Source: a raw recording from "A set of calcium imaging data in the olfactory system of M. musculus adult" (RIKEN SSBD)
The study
In vivo two-photon GCaMP imaging of olfactory sensory neurons, their axon terminals in glomeruli, and mitral/tufted cells. The collection was made to compare activity during nasal airflow (natural breathing, artificial sniffing or continuous flow) and during odors at several dilutions.

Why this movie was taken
It is one recording of many, from a living adult mouse, of olfactory bulb glomeruli (mitral/tufted cell dendrites, inferred). The odor is benzaldehyde 1:2000 (inferred from the file label 'bz2000'), with artificial sniffing, one cycle per 0.6 s (inferred). GCaMP brightens when calcium rises; its variant is not recorded. Both panels show the same 497 x 24 µm strip, 0.66 µm per pixel, enlarged 3x. Top: lightly smoothed fluorescence in gray, fixed contrast. Bottom: dF/F against the mean of 36-41 s, 4 µm blur: black no change, red +30%, yellow +80%, white +150% or more, blue -25%, cyan -50%. Detector offset was not subtracted. The 265 frames, 0.106 s apart, each average 3 scans and cover 36.0-63.9 s of a 70 s recording. Stimulus times are not recorded; onset near 43 s is inferred from signal timing in sampled trials of this series, and the offset is unknown. No breathing trace, motion correction or bleaching correction. The narrow strip may cut structures off. The recording was not chosen for what it shows and may be uneventful.

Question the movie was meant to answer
Does fluorescence in the strip change around the inferred odor time, and if so where, in which direction, for how long, and with any rhythm at the sniff rate?

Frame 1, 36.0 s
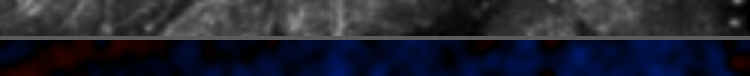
The strip crosses the glomerular layer of a living mouse's olfactory bulb, where sensory axons carrying the same odorant receptor converge and release glutamate onto the apical tufts of mitral and tufted cells. GCaMP, probably in those tufts, reports the calcium that enters during synaptic drive and spiking. Two broad patches of finely textured neuropil are probably glomeruli, and the dark gap between them could be a vessel or unlabelled tissue. Oblique streaks at one end look like dendrites or other processes in passage, and the compact spots at the opposite end may be small somata or processes cut across.

Each artificial sniff should draw air over the nasal epithelium. In other work, airflow alone can drive sensory neurons mechanically, so these glomeruli may already follow the 0.6 s cycle before benzaldehyde arrives. The experiment asks whether the odor adds excitation, suppresses that activity or changes its rhythm.

For now the tissue is near rest: most of the neuropil sits slightly below its own 36–41 s average, while the streaked end sits slightly above. The shared dip may be a low point in sniff-locked or spontaneous activity, though one frame cannot separate that from slight tissue movement; the opposite sign along the oblique processes could easily be such movement.

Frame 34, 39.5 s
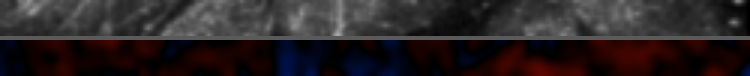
Some glomeruli already follow a clock before any odor. Beyond the small dark notch in the first broad patch, tuft calcium swings by about 6% above and below rest every 0.60 s, which matches the inferred sniff: it is high at 36.3, 37.0, 37.6, 38.1, 38.7 and 39.3 s. The dip at 36.0 s was therefore a low point of this cycle. The neuropil beyond the dark gap follows almost in step at about 4%.

The neuropil before the notch hardly takes part, at about 1%, and the change in rhythm falls within some 15 µm at the notch. The first patch therefore probably holds two glomeruli, each fed by a different receptor's axons, rather than the one I suggested. At 39.5 s the two sides differ in sign because the neighbour has already started to fall from its latest high.

Air drawn over the epithelium probably drives this rhythm mechanically; in anesthetized rats, deodorized airflow gives mitral/tufted cells a respiration-like pattern (PMC3027679). Tissue movement fits poorly, because sideways motion at this rate is only about 0.1–0.2 µm and should not stop at the notch. Faint odor in the air stream remains possible.

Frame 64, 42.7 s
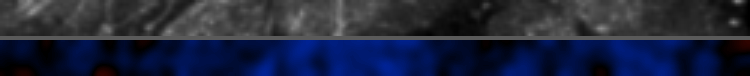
The glomeruli keep following the sniff-like cycle, and the shared low at 42.7 s is mainly its latest trough. The neighbour beyond the notch is high at 40.5, 41.2, 41.7 and 42.2 s, weakly so at 40.0 s, and low at 40.2, 40.9, 41.5, 42.0 and 42.7 s. At 42.7 s its tufts lie about 10% below rest, no deeper than at 40.2 s, so calcium is not entering a slow decline.

This low is broader than most, however. The first glomerulus, which hardly joins the cycle, also sinks about 6%, and the territory beyond the dark gap about 8–10%. A weaker inhalation, inhibition from periglomerular or short-axon cells, or a slight focus shift could widen it. It precedes the inferred odor time, so I would not call it odor suppression.

The repeated return to rest rules out bleaching as the cause of these lows. One missed or weak high, at 40.0 s, suggests that individual sniffs differ in the drive they bring.

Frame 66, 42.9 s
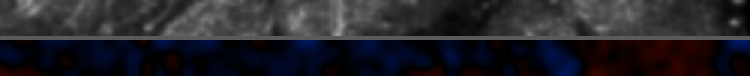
The territory beyond the dark wedge in the second patch is probably starting its next sniff pulse. Its tufts climb from about 8% below rest at 42.7 s to about 3% above it at 42.9 s, over roughly 90 µm of neuropil, and the last high there came about 0.6 s before. So small a rise lies within its usual pre-odor swing, and sensory axons driven by airflow could produce it without benzaldehyde.

The rise stops at the wedge, beside which the adjoining neuropil is still slightly low, and the compact spots at the end do not clearly join. The second patch may therefore also hold two glomeruli with different receptor inputs.

Elsewhere the shared low is easing back toward rest, with the first glomerulus and its neighbour both within about 2–3% of it. The timing is close to the inferred odor onset, but nothing yet exceeds the ordinary cycle.

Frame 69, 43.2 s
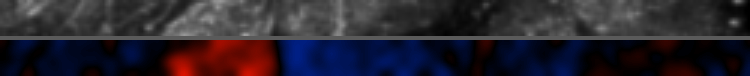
A glomerulus in the first patch, between the oblique processes and the small notch, begins to respond. Its tufts sit near rest at 43.1 s, then about 70 µm of neuropil brightens together to about 15% above it within a frame. This glomerulus barely followed the earlier cycle, so the rise is outside its usual range and would fit synchronous glutamate release from axons sharing a receptor, near the inferred benzaldehyde onset. One frame cannot show that it will last.

The rise stops abruptly at the notch, beyond which the neighbour lies about 8% below rest. That low is where its own 0.6 s cycle should be, so inhibition from the first glomerulus is not needed to explain it. The neighbour's preceding high, due near 43.0 s, was unusually weak.

The far territory beyond the wedge peaks about 7% above rest at 43.0 s and returns almost to rest by 43.2 s, the size and course of an ordinary sniff pulse.

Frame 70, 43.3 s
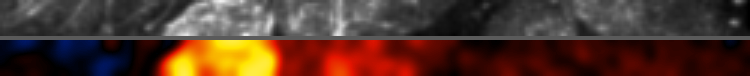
The first glomerulus is now clearly excited: calcium in its tufts climbs from about 15% to 70% above rest within one frame, across the same 70 µm or so of neuropil. A second consecutive, larger rise that brightens the fine texture in place fits a synchronous volley from sensory axons sharing a receptor, probably reaching mitral/tufted tufts as benzaldehyde arrives. Motion is a poor explanation, because the oblique processes beside it stay near or below rest.

Across the notch, the neuropil flips from about 8% below rest to 15–30% above it, most strongly partway toward the dark gap, and the second patch rises only to about 7%. The neighbour's ordinary sniff rise was due now, but this one is already far larger. The later, weaker rise beyond an abrupt border suggests a neighbouring glomerulus with less sensitive input. In other work, earlier activation goes with stronger responses and probably with more sensitive receptors (PMC12236928), though scattered light could contribute close to the border. Whether this is one sniff's burst or a sustained response remains open.

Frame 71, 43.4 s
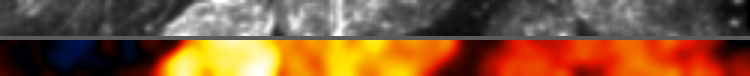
Excitation has now spread to every glomerular territory in the strip, in a staggered order. Calcium in the first glomerulus climbs to about 100% above rest. Its neighbour across the notch jumps from about 20% to roughly 60%, and the second patch, almost at rest one frame earlier, reaches about 30–50%. Sensory axons carrying several receptors are probably releasing glutamate within one inhalation, with the best-driven input leading by 0.1–0.2 s. In other work, such latency differences probably reflect receptor sensitivity (PMC12236928).

Airflow could drive part of this volley: in another trial over the same strip, increased nasal airflow alone excited these territories at the same time. There, however, the first glomerulus did not lead, so its head start is probably an effect of the odor.

Light scattered from the first glomerulus is a poor explanation, since the dark gap stays near rest and the second patch rises beyond it. The oblique processes remain at or slightly below rest, so they are not yet driven. Uncorrected detector offset shrinks the measured rise most in dim neuropil, so the second patch's true rise may be larger.

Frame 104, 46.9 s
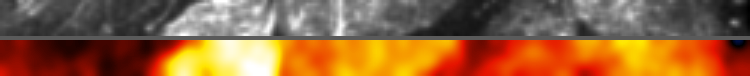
The glomeruli hold a sustained response, and a strong sniff-like rhythm rides on it, so each inhalation probably delivers a fresh volley from sensory axons. After the strongest point near 44.0–44.1 s, the neighbour swings by about 30 percentage points and the far territory by about 35–40, with highs at 44.8, 45.3, 45.9 and 46.6 s. This far exceeds the pre-odor swing, more than brightening of a moving tissue would give.

The first glomerulus, almost silent in that cycle before, now joins it and peaks about 0.1 s ahead of its neighbour. Benzaldehyde probably recruits its axons earlier in each sniff. It also starts highest, near the display's limit, and is still above 100% at 46.9 s.

The decline is uneven: the neuropil before the wedge falls to roughly 40%, whereas much of that beyond it stays near 60%, reviving the case for two glomeruli. Receptor adaptation, presynaptic inhibition or weakening odor delivery could each cause this. Under increased airflow alone, all territories had fallen to about 20–35% by 46 s, so the odor probably sustains this response. The oblique processes rise late, from 43.5 s, to about 20–25% by 44.1 s.

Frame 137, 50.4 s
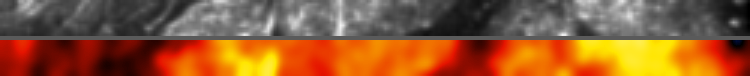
The glomeruli begin to move in opposite directions on average, while each keeps its sniff-like pulses. Averaged over a cycle, the first glomerulus declines steadily from about 110% to 75–80%, holding highest beside the notch. Its neighbour eases from about 75% to 57%. The second patch reaches its low near 48 s; beyond the wedge its peaks then recover from about 90% to above 100% by 50.2 s, making that territory the most active.

Fading odor delivery or bleaching should lower everything, so neither explains this alone. Adaptation of the first glomerulus's sensory neurons would fit, as prolonged odor can reduce glomerular input at the periphery (PMC4585128); inhibition of their terminals would fit too. The far recovery may reflect slower recruitment or release from inhibition.

The first glomerulus still peaks about 0.1 s before its neighbour in each cycle, so at 50.4 s it is already in its trough while the far territory is still falling.

At the strip's end, one spot among the processes climbs from about 20% to 30%, with its brightest part near 45% at 48.7 s, as the first glomerulus dims. It therefore probably has its own drive rather than scattered light.

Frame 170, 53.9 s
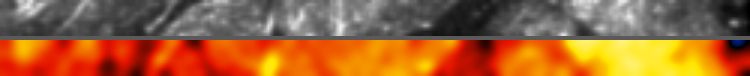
The network has settled into a redistributed state that still pulses at the sniff-like rate: mitral/tufted tufts remain excited about ten seconds after onset, but the balance keeps moving away from the first glomerulus. Over a cycle its neuropil averages about 50% by 53.9 s, down from 75–80%, while a narrow process beside the notch stays near 90%. The neighbour averages about 50%, and the territory beyond the wedge holds near 80–87%, peaking at about 100% in every cycle.

The strengthening at 52.0 s, weakness by 53.4 s and recovery at 53.8 s are separate highs and lows of the 0.6 s cycle. The first glomerulus now peaks about 0.15 s before its neighbour, a little earlier than before, whereas the neighbour keeps its pre-odor timing. An odor-specific change in when tufts fire within the sniff would fit.

The oblique processes rise from about 17% to 25–30%, and the spot among them from about 30% to 55%, with its brightest part near 70%. This suggests delayed drive to other cells. The compact structure that dims at the opposite end is cut by the strip's edge, so a shift of under 1 µm could explain it without inhibition.

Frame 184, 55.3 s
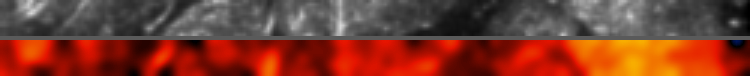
The strong glomerular response is ending, probably because the stimulus stops near 55.0 s. Until then the tufts keep the sniff-like rhythm: the neighbour beyond the notch peaks at 53.8, 54.4 and 54.9 s, about 0.57 s apart, and the far territory peaks near 100% each time without weakening. By 55.3 s all territories have dropped below their previous troughs: about 20% in the first glomerulus, 23% in the neighbour, 25% before the wedge and 50% beyond it.

In the airflow trial over the same strip, the remaining excitation also ends near 55.0 s, so a shared delivery time of about 12 s, beginning near 43.2 s, would fit better than adaptation or inhibition. GCaMP decay would then smooth the fall.

At 54.1 s the neighbour is in its trough near 30% while the first glomerulus holds near 40–50%. The first glomerulus reaches its high at 54.2 s, about 0.15–0.2 s before the neighbour, so this difference is one of phase: the two territories keep separately timed input from the same sniff.

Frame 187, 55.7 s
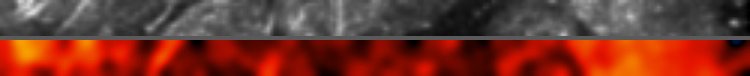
Excitatory drive is being withdrawn from most glomeruli, because tuft calcium keeps sinking instead of giving its next sniff pulse. The neighbour's last high was at 54.9 s and the next was due near 55.5 s; it only pauses near 24% at 55.4 s, then falls to about 14% by 55.7 s, and a bright process within it dims in place. The first glomerulus slips from about 19% to 11–14%. The territory beyond the wedge eases only from about 50% to 38%, so it keeps more drive or loses it later. Odor offset with GCaMP lag would fit, and the airflow trial over this strip ends at nearly the same time.

The oblique processes and the spot among them instead rise, from about 20% to 32% and from about 45% to 60%. This weakens bleaching and uniform loss of input. Delayed drive or disinhibition of other cells would fit. A local focal shift remains possible, but the airflow trial shows no such late rise.

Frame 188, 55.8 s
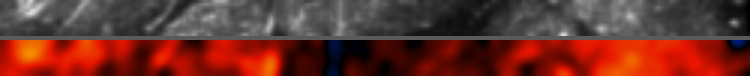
The first glomerulus regains calcium while its neighbour reaches rest, so drive to the strip is not ending everywhere at once. Its neuropil climbs from about 14% to 22% within one frame, and to about 30% near the notch, while the process beside the notch reaches about 50%. A fresh volley from its sensory axons could do this, perhaps drawn by odor still in the nose or tubing.

The rise stops at the notch, beyond which most tufts fall from about 14% to 5%. The neighbour was near the low point of its own 0.6 s cycle at this time, on top of its offset decline, so lateral inhibition is not needed to explain the opposition. The sharp border again favours separately driven glomeruli.

The bright process within the neighbour dims to slightly below rest in a narrow band. It swings more than the tissue around it in every cycle, so this drop also suits the sniff-like trough better than loss of focus.

The territory beyond the wedge holds near 35%, still excited.

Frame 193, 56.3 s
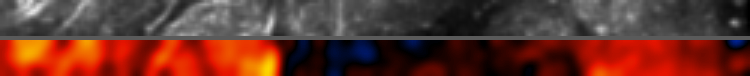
The strip has split into an excited side and a resting side, and both still show the sniff-like cycle. The first glomerulus rises to about 39% by 56.0 s, dips to 31% at 56.2 s and is climbing again by 56.3 s, with the process beside the notch at about 70–80%. Renewed axonal volleys, probably carrying residual odor, would fit.

The neighbour across the notch stays around rest but makes a small high of about 7% at 56.1 s, two cycles after its last strong one at 54.9 s, then falls again. Its bright process follows the same course, so it had not simply left focus. Before the wedge, the second patch loses most of its remaining excitation, to about 8%; beyond it, tufts ease to about 24%. These unequal losses favour separate glomerular inputs.

The first glomerulus and its neighbour are now out of step rather than scaled copies. Lateral inhibition could contribute, but different timing of each glomerulus's input within the sniff is enough. The oblique processes stay raised, near 30%, so they follow another course again.

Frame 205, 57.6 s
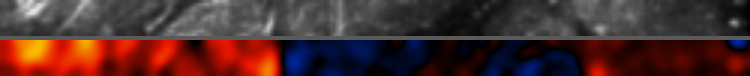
The last strongly driven glomerulus of the second patch now loses its excitation, probably because its axonal input has stopped. Beyond the wedge, tuft calcium makes one small final pulse, to about 32% at 56.6 s, then drops to about 13% by 56.9 s and settles near 7–10%; a compact spot beside the wedge stays near 25%. Before the wedge, the neuropil reaches rest. This staggered ending fits odor offset with input-specific decay, though adaptation or inhibition would also fit.

The first glomerulus remains excited in pulses, peaking near 49% at 56.5 s and 48% at 57.0 s before easing to about 20%. With its 56.0 s high, these peaks continue the roughly 0.6 s cycle seen since before the odor. Its neighbour is low at 56.5 and 57.0 s and near or above rest at 56.7 and 57.3 s, which is simply its own unchanged timing. The first glomerulus has moved earlier in the cycle, now about 0.2–0.3 s ahead. The opposition therefore need not be lateral inhibition, and it is too selective for tissue tilt. The oblique processes stay raised, so input loss is not strip-wide.

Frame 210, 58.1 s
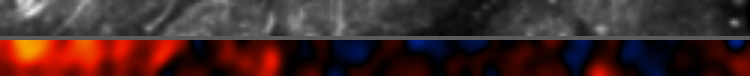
The first glomerulus gives one more, weaker burst and then loses most of its remaining excitation, so drive to its tufts is probably ending last among the glomeruli. Its calcium climbs from about 20% to 27% at 57.7 s, and to 35–40% nearest the notch, then falls to roughly 8% by 58.1 s, deeper than its recent troughs; the process beside the notch still holds near 30%. This fourth peak comes about 0.6 s after the last, so the waning response still follows the cycle, perhaps as the last odor clears.

Its neighbour is again lowest at 57.7 s and back at rest by 58.0 s. It keeps the timing it had before the odor, so release from lateral inhibition is not required. A rhythmic focus change would have to move adjoining neuropil in opposite directions across the notch, and fits less well.

Beyond the wedge, tufts reach rest apart from the compact spot. The oblique processes stay raised at about 30%, and the spot among them averages about 70% at 58.0 s, so they follow a different time course.

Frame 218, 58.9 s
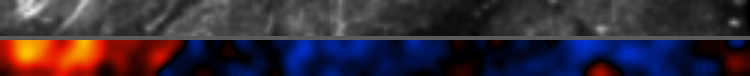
The first glomerulus reaches rest without another burst, so all the main glomerular neuropil has now lost its excitation. Its tufts stay at about 5–7% at 58.2–58.4 s, when the next peak was due, and the process beside the notch fades to rest by 58.8 s. Clearance of residual odor with GCaMP decay would fit, as would inhibition.

The neighbour dips at 58.2 s, rises to about 6% at 58.5 s, and falls to about 8% below rest by 58.9 s. Its 0.6 s cycle therefore continues at about its pre-odor size without any matching peaks in the first glomerulus, which argues against reciprocal inhibition as its source and favours ordinary sniff-driven input. The second patch sinks about 5–8% below rest on both sides of the wedge, perhaps from reduced tonic input, though bleaching or defocus could contribute.

The spot among the oblique processes climbs to about 80% by 58.6 s, with a second one close behind, before both ease slightly. They brighten in place while nearby processes change little, which fits delayed firing in particular cells better than a general focal tilt.

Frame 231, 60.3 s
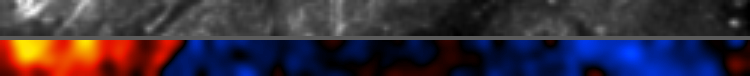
The glomeruli stay out of their excited state, and the neighbour beyond the notch is back to its pre-odor rhythm, as sniff-driven axonal input should produce. Its tufts are near or slightly above rest at 59.1, 59.7 and 60.4 s and lowest at 58.9, 59.5 and 60.1 s. The swing is about 5% each way, against 6% before the odor, and its timing has not shifted. The first glomerulus does not join.

Beyond the wedge the effect is different: tufts sink to about 15% below rest, and to 25% at the deepest, and their sniff-like rhythm has all but vanished, from about 4% before the odor to under 1%. Loss of both tonic level and rhythm fits post-odor suppression or adaptation of that input. Bleaching or slow defocus could lower the level but should not remove the rhythm so completely. The compact spot beside the wedge fades to rest.

The oblique processes stay raised, with their spot near 70–80%. A lasting focal shift is possible, but delayed, prolonged firing fits their in-place brightening.

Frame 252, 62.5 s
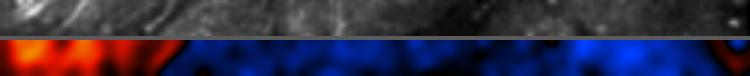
The oblique processes begin to lose their late calcium rise while the glomerular tufts stay at or below rest, so these cells probably follow their own slow course of declining drive. The brightest spots fall from about 80% to 45–50% by 61.8 s, then level or regain slightly, while the processes stay in place. If a tissue tilt were simply reversing, the territory beyond the wedge should recover in step. It stays about 15% below rest, which weakens that explanation, although a local focus change remains possible.

That far low has stopped deepening, so steady bleaching alone fits less well; lasting inhibition, adaptation or reduced tonic input could hold it there. It is not special to benzaldehyde, because in the airflow trial the same territory ended equally low, though it kept part of its rhythm there.

The neighbour beyond the notch still cycles, near rest at 60.8–60.9, 61.6 and 62.2 s and about 7–10% below it at 60.6, 61.3, 61.9 and 62.5 s. Its mean level is slightly lower than before the odor, but its 0.6 s input continues.

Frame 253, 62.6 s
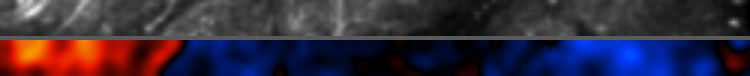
The neighbouring glomerulus receives its next small sniff-like pulse on top of its post-odor resting state. Between 62.5 and 62.6 s its tufts climb from about 10% to 3% below rest, with little lateral shift of its bright process. The previous high was at 62.2 s, so the rise begins where the 0.6 s cycle predicts, and its size is the usual one.

The first glomerulus stays about 6% below rest and the territory beyond the wedge holds its low near 15%, so the change is not a strip-wide brightening. Airflow-driven axonal input confined to this glomerulus would fit; a focus movement should also affect the adjoining neuropil beyond the notch. The oblique processes stay raised with little change, so their decline has paused for now.

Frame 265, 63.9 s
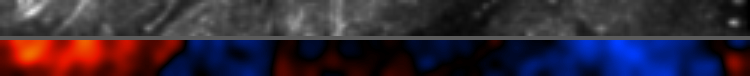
The neighbouring glomerulus keeps its weak 0.6 s rhythm to the end, probably because airflow still drives its sensory axons after the main response. Its tufts reach slightly above rest at 62.8 s, 63.4 s and 63.9 s and fall to about 7% below it at 63.1 and 63.7 s. The cycle has the same timing as before the odor, so it behaves like an outside clock rather than an after-effect of benzaldehyde. The first glomerulus stays about 7% below rest and the far territory about 15%, both almost without rhythm, so the neighbour's input is its own and sniff-driven activity is missing in glomeruli that the odor excited strongly.

Slight movement is present: a compact spot at the far end dims at similar times. It cannot easily account for a rhythm that ends sharply at the notch.

The brightest oblique processes stay near 45–55%. The strip therefore ends without returning to its pre-odor pattern. Lasting suppression or adaptation in some glomeruli and delayed drive in other cells would fit. In the airflow trial the same processes had returned to rest, so their late rise probably depends on the odor, although a local focal shift in this single trial is not excluded.

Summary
In glomeruli, sensory axons sharing one receptor excite mitral/tufted tufts, while local interneurons can inhibit both. GCaMP, probably in those tufts, reports the resulting calcium. Before the odor, the neighbour beyond the notch and the far territory already pulse by about 6% and 4% every 0.60 s, while the first glomerulus hardly does. At 43.2–43.3 s the first glomerulus rises to about 70% above rest, ending sharply at the notch; by 43.4 s its neighbour and the second patch have joined, probably as benzaldehyde arrives. All are strongest near 44.0 s and pulse strongly with every cycle. The first glomerulus then declines, while the far territory recovers to peaks near 100%. Strong excitation ends after 55.0 s in most territories, but the first glomerulus gives further pulses until about 58 s. The far territory then sits about 15% below rest and loses its rhythm, the neighbour resumes its pre-odor rhythm, and the oblique processes stay raised through 63.9 s. Suppression or adaptation and delayed drive could explain this ending; a local focal shift is not excluded.

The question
The movie answers yes on change, place, direction and rhythm. Fluorescence rises first in the first glomerulus (43.2 s), then in its neighbour (43.3 s) and the second patch (43.4 s). Excitation lasts about 12.5 s in the neighbour, 13–14 s in the second patch and 15 s in the first glomerulus. Decreases are weaker and later: the far territory falls below rest from about 58 s and remains there. A 0.60 s rhythm is present throughout in the neighbour, with timing that does not drift over 28 s, as an artificial sniff should give. It grows to about 15–19% above and below the mean in the neighbour and far territory during the response, and appears in the first glomerulus, about 0.1–0.15 s ahead of the neighbour. Sideways tissue motion at that rate is only 0.1–0.3 µm, and the rhythm's sharp step at the notch fits movement poorly. Without a sniff record, locking to the sniff itself is inferred. In an airflow trial over the same strip, excitation began and ended at nearly the same times, but it fell to about 20–35% by 46 s, the first glomerulus did not lead, and the processes returned to rest. The sustained response, the lead and the late activity are therefore probably odor effects, from one trial of each kind.

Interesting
1. The odor changes when the first glomerulus is active within each sniff. It leads its neighbour by about 0.1 s early, 0.15 s late and 0.2–0.3 s in the pulses after offset, while the neighbour keeps its pre-odor timing. This looks like phase coding by receptor-specific drive, with odor adding to airflow input. I am confident of the lead, less so of its cause. Repeated trials with other odors and a sniff record, with axon terminals and tufts imaged in separate colours, would test it.

2. The oblique processes rise late, with one spot reaching about 80% near 58.6 s as the glomeruli return to rest. Particular processes brighten in place while others nearby do not, and the airflow trial shows no such rise. Delayed firing or disinhibition would fit. My confidence is moderate to low, because a local focal shift remains possible; volumetric imaging with a calcium-insensitive label would separate them.

3. After the main response, the neighbour returns to its pre-odor rhythm, whereas the far territory loses nearly all of its own and stays low. The low level also follows increased airflow, but there part of the rhythm survives. Suppression or adaptation of some inputs while airflow still drives others could explain this. My confidence is moderate. Odor-free sniffing, changed sniff rates and continuous flow, with motion and bleaching controls, would test it.

